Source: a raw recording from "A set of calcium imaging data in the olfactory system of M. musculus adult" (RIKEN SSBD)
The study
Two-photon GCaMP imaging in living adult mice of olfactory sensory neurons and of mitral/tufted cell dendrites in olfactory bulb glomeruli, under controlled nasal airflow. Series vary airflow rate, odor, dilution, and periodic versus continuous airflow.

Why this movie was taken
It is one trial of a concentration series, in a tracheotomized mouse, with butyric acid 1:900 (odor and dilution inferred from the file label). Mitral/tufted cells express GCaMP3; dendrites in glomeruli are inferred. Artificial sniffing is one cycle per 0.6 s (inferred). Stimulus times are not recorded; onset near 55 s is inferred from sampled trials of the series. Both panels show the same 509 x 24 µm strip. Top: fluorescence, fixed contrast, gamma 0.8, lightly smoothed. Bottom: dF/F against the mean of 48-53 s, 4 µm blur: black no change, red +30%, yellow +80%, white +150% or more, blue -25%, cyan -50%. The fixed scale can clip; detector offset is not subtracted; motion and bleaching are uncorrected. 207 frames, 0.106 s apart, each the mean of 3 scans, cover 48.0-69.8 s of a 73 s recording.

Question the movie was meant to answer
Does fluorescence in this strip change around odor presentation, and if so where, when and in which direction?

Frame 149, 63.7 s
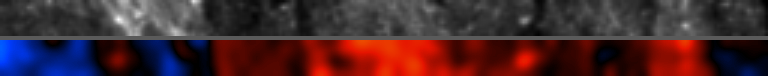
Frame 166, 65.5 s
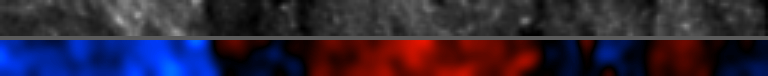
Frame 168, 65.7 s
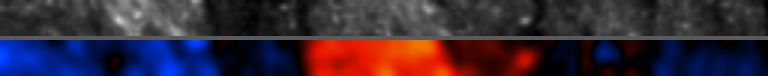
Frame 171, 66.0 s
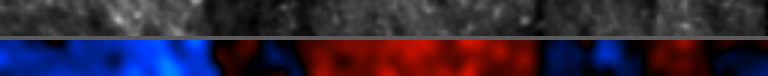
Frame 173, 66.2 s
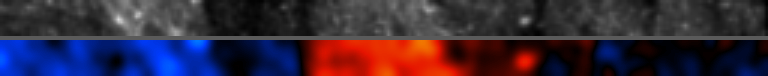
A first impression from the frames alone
A glomerulus that barely followed airflow before odor pulses on every cycle for about 7 s after the response drops. Seen: the middle tufts moved only 1-2% per cycle from 48 to 55.4 s. After the general drop near 62 s they pulse every ~0.6 s, and once the slow drain levels off the pulses hold at about +15% to +35% (sharp upstrokes at 65.7, 66.2, 69.3 and 69.8 s). Pulse height stays near 20 points while the slow component fades, so the pulses look freshly driven and not like a decaying indicator tail. Established: airflow alone can drive some sensory neurons. Inference: odor may leave this channel temporarily coupled to airflow, through residual odor, a lasting change in mitral/tufted excitability or sensory release, or altered inhibition. Residual odor is the simplest reading, but the near-constant pulse size for over 3 s fits simple washout poorly.

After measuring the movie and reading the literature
Glomerulus keeps pulsing with airflow after odor fades
In one trial, two of nine measured patches of mouse olfactory bulb, which barely followed the nose's airflow rhythm before an odor, pulsed four to six times more strongly on every artificial sniff for at least 6 seconds after the main odor response fell; whether leftover odor or a lasting change in the circuit causes this was not tested.

No blank trial, repeat, odor sensor or second movie was available, so the cause is untested; what follows is one odor presentation in one mouse.

In this tracheotomized mouse the nose is ventilated about every 0.6 s while mitral/tufted dendrites are imaged. Before odor the broad middle territory hardly followed the rhythm: 3.3% dF/F peak to trough. After 64 s its left part pulsed by 19.6%. All 11 of 11 late cycles exceeded the largest pre-odor cycle, in both panels, and the gain survives division by the raised mean (4.7-fold). Of nine territories, two gained strongly, one barely changed and six pulsed less than before odor. This is therefore local, not a general rise in rhythm. Lateral motion, clipping, blur and scan averaging do not account for it; axial motion is unmeasured.

Three parts of the description need correction. Pulsing did not start after the drop; it is visible from about 57 s in the gray panel and was 16% on the plateau. The territory has at least two compartments: the right one loses most of its pulsing near 63 s and regains it at about 66.3 s. And seven seconds is only how long we can watch.

The pulses are freshly driven: height stays flat or rises slightly, whereas another territory's signal falls with a time constant of 0.44 s.

Residual odor is my slight favourite, about even odds. The two gaining territories were the first of nine to respond and showed the two highest peaks, so they may report traces of odor. But the measurements also count against it. The next territory to respond, with the strongest odor pulsing, lost it within about a second. The left compartment shows no decline in 6 s. The right compartment's pulses return late, near the airflow phase of two reference territories and far from its own odor phase. Phase in the left compartment lies between its odor and airflow values and does not decide. A lasting change in excitability or inhibition is nearly as likely. The post-odor pulses are shifted from the weak pre-odor rhythm by 26-97 degrees depending on reference, so they are not simply that rhythm enlarged.

The record has no paper text, and the probable source, Iwata, Kiyonari and Imai 2017, could not be opened. The nearest paper opened, PMC6597857, puts brief post-odor transients under artificial inhalation down to incomplete clearance; glomerular activity outlasting odor by seconds is also known. What remains is sustained sniff-locking above the tissue's own pre-odor level, not found in one search of a collection lacking the closest papers. Decisive tests are odor-free airflow through a clean line with a photoionization detector, blanks and longer recordings.

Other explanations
1. Lasting change in mitral/tufted excitability, inhibition or network state that boosts airflow-locked input. About 38%, inferred. For: stable or growing height; stable phase; delayed return in the right compartment near reference airflow phase; 6 of 9 territories pulse less, so the field changed state in both directions. Against: pulses are not a simply enlarged copy of the pre-odor signal. The left compartment's shift relative to four references is 26, 34, 67 and 97 deg, the right's 39, 45, 79 and 108 deg. The references themselves moved between -49 and +21 deg, and the small pre-odor signal may include neighbour light, so this objection is moderate.
2. Changed airflow sensitivity or release of sensory neurons. About 5%; not imaged.
3. Indicator decay tail. Under 2%: repeated upstrokes every 0.6 s without decline.
4. Motion, focus or display artefact. About 3%: see observation; axial motion untested.
5. Spontaneous state drift unrelated to odor. About 2-3%: one trial, no blank.

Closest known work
Nearest opened: PMC6597857 (passages opened): artificial inhalation and two-photon imaging of mouse mitral/tufted cells; small transients just after odor are attributed to probable incomplete odor clearance. Same type of preparation and same simplest explanation. Left as new: sniff-locking held for at least 6 s without decline, several-fold above the same tissue's own pre-odor rhythm.
PMC13066794 (passages opened): mitral/tufted glomerular activity persists for seconds after odor, with OFF responses, odor timing verified by photoionization detector. Same persistence in the same structure; passages read contain no sniff-by-sniff pulse analysis.
PMC8059884 (passages opened): some glomerular glutamate signals return slowly to baseline after odor offset. Same slow tails in input; no gain of rhythm reported in passages read.
PMC13116878 (passages opened): airflow drives glomeruli unequally, citing Iwata 2017; no post-odor change in passages read.
PMC12236928 (passages opened): larger responses start earlier; relevant to phase only.
Patterson 2013 afterimage paper (PMC3761593, not openable) and Matsumoto 2009 persistent discharge (not opened; cited in PMC8059884): possibly closer, known here only by title.

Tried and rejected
A common-frequency fit over the whole record gave 1.62 Hz and spurious phase drift, because phases jump with odor; rejected for the 0.6 s cycle (pre-odor fits 1.671-1.673 Hz). Absolute phase across 15 s changes strongly with small frequency errors, so only phase relative to other territories is used, and it did not separate the explanations for the left compartment. My first draft counted its phase as support for residual odor and gave the net shift as 30-65 deg; four references give 26-97 deg, so that support was withdrawn and the probability lowered. Absolute dF/F from the gray panel is not trusted because its black level is unknown; it is used for change, ratio and phase. An onset threshold of 5 SD failed for one territory (script error) and was replaced by 3.5 SD. Brightening alone, indicator tail and lateral motion were rejected as explanations. One search for post-odor enhancement of respiratory pulsing in glomeruli found no matching report.

